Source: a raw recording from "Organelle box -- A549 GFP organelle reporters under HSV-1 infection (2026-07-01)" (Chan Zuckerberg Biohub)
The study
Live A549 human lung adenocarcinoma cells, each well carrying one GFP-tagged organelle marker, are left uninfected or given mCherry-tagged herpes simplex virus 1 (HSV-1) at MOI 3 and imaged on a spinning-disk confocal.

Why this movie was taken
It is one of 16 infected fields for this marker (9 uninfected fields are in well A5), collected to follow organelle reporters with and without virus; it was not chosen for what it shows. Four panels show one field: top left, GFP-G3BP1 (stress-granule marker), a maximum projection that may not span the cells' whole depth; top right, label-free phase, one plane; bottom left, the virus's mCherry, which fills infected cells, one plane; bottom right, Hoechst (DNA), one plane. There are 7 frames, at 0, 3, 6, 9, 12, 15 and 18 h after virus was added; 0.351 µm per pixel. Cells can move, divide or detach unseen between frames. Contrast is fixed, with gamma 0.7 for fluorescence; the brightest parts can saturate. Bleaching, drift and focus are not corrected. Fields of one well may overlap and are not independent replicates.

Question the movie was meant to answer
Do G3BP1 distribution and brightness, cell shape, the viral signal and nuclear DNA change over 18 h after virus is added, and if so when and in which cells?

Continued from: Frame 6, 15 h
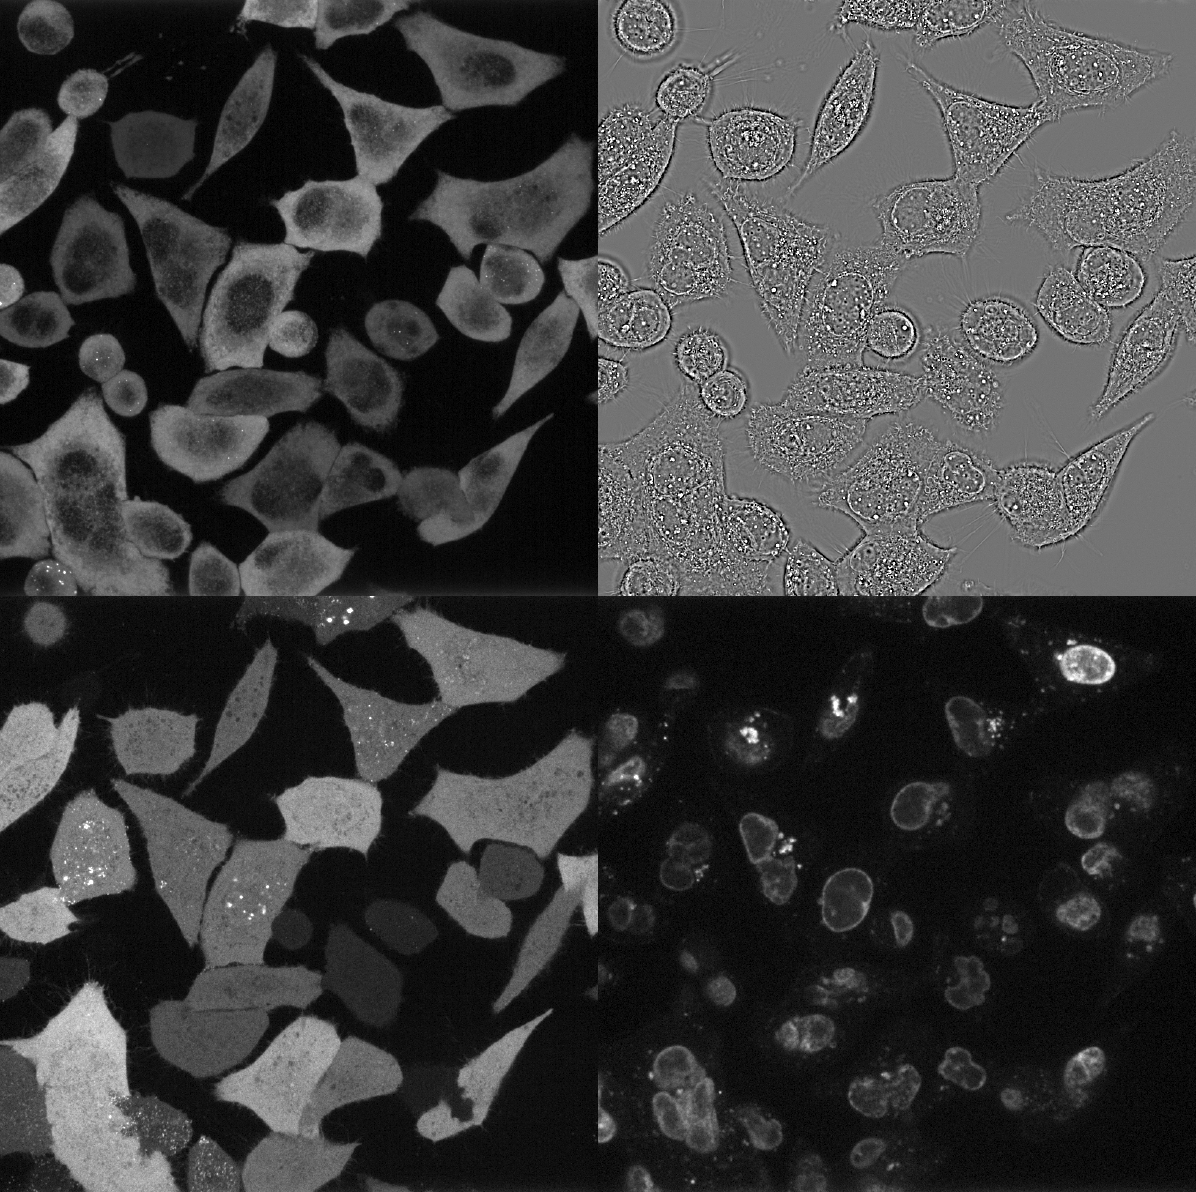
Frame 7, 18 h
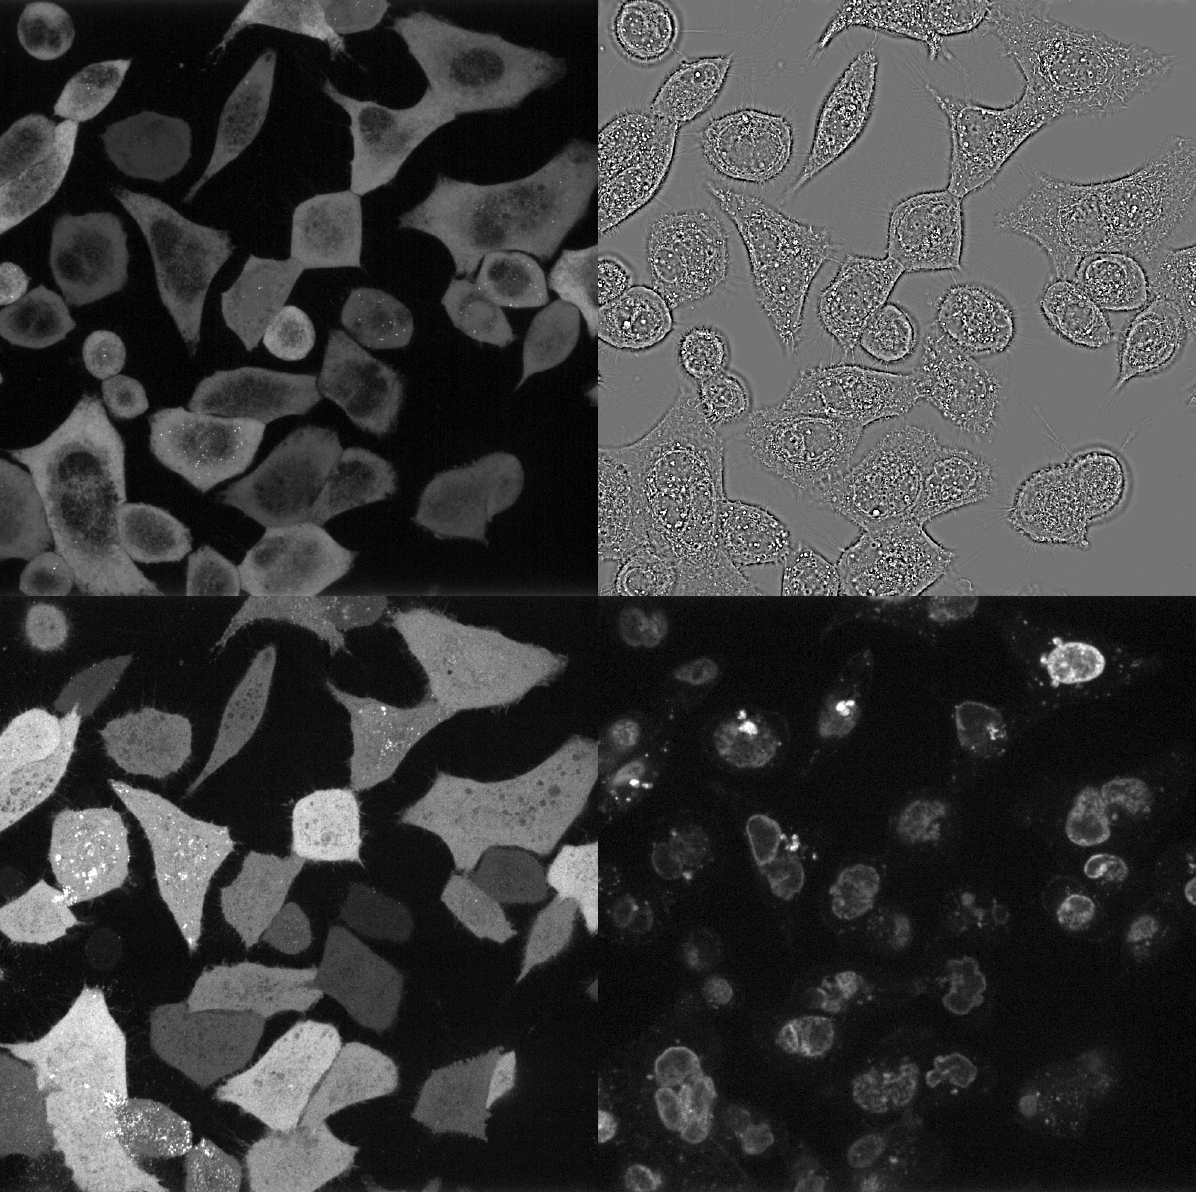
Viral expression is reaching the last dark cells while early expressers contract. mCherry rises strongly in the triangular cell, along with bright puncta, and becomes just detectable in one of the compact pair near the binucleate cell, so that cell was probably a late expresser rather than blocked. The collapsed, previously granulated cell has re-spread into a spindle and now carries mCherry, so its rounding was reversible and not death.

The split between granules and expression weakens further: the kidney-shaped cell, already mCherry-positive, gains many G3BP1 puncta, and a strong expresser in the cluster near the open area gains a few, beside the neighbour that has kept its puncta. If these are stress granules, viral suppression is incomplete or lapses late. The granulated cell at the lower left edge has lost most of its puncta.

The cell beside the triangular one and the bright cell above it have shrunk. The first loses roughly 60% of its total G3BP1 signal and the second also dims, although mCherry holds or rises in both, so late expressers probably lose G3BP1 itself as they contract. Their rimmed nuclei now look lobed or grainy; contraction probably deforms them or shifts them out of plane. Vacuoles enlarge in the large binucleate cell at the edge of the open area. The field shows widespread late infection and cytoskeletal strain, but no mass lysis by 18 h.

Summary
G3BP1 disperses in the cytoplasm while translation runs and condenses into stress granules when initiation stalls. HSV-1 is known to counter this stall through vhs, Us11 and ICP34.5 (PMC6821131). At 0–3 h the A549 cells showed no viral mCherry and no clear granules, but by 3 h nuclear Hoechst and G3BP1 had dimmed more than in uninfected wells. At 6 h mCherry appeared in about four cells, many cells had retracted, and bright puncta, probably stress granules, formed in cells without clear mCherry. By 9 h more than half the cells expressed mCherry and mostly kept G3BP1 dispersed, granules persisted or grew in dark cells, and Hoechst formed rims around dimmer nuclear interiors. At 12–15 h expression reached most of the layer, early granules waned, a few weak or moderate expressers held new ones, and several cells spread again. By 18 h nearly all cells expressed mCherry at very unequal levels; some contracted and lost G3BP1 signal, others became vacuolated, and a few gained puncta. Viral suppression of the stress response probably explains the dispersed G3BP1, but no signalling was measured.

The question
With the uninfected fields, this movie answers much of it. mCherry appears at 6 h, covers most cells by 12 h and nearly every cell by 18 h. Multi-punctate granules form in a minority of cells, mainly dark ones at 6–9 h and some expressers from 12 h; two other fields of the well also show them, while three uninfected fields show only isolated spots. G3BP1 brightness within cells falls about 43% over 18 h here, and 35% in two other infected fields, against 5–16% in uninfected ones, so bleaching explains only a small part. Its nuclear-to-cytoplasmic ratio rises from about 0.3 to 0.6–0.7 and stays high, while controls stay at 0.2–0.3; thicker cells in projection could contribute. Cell cover falls from 73% to about 50%, mostly between 3 and 9 h, with partial re-spreading, while uninfected cells spread to 87–96% cover and their nuclear counts rise by more than half. Nuclear Hoechst drops by over half by 6 h, against about a quarter in controls. Rimmed nuclei are common from 9 h and also occur in cells without clear mCherry; lobed nuclei were present at 0 h. These changes go with infection of the well, but each condition is one well, so a well effect remains possible, and sparse frames limit cell-by-cell assignment.

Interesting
1. Granules may precede late viral expression. The elongated upper-left cell held about 9, 31 and 8 granules at 6, 9 and 12 h, rounded with almost none at 15 h, and carried mCherry at 18 h. A stress response could delay infection, or a low virus dose could delay both expression and suppression. Confidence is low: few cells, uncertain identity. Imaging every 10 minutes with and without PKR knockout or ISRIB would test this.

2. Expressing cells diverge late. By 15–18 h some hold round mCherry-excluding spaces, most clearly the large spread cell at the right; others collect bright mCherry puncta; and at least two contract while losing about half or more of their G3BP1 signal, though mCherry holds or rises. I am confident of the differences, not their causes. LAMP1 and dextran labelling, electron microscopy, and a second cytoplasmic reporter to separate leakage from G3BP1 loss would help.

3. Cells probably fuse. Three neighbours at 3 h gave way to one trinucleate cell at 6 h, among the earliest and brightest expressers, and two neighbours at 9 h gave way to one binucleate triangular cell at 12 h, each with evenly shared mCherry. Confidence is moderate, because overlap or migration between frames could mimic fusion and binucleate cells also occur without virus. Mixing two differently labelled cell populations would test it.

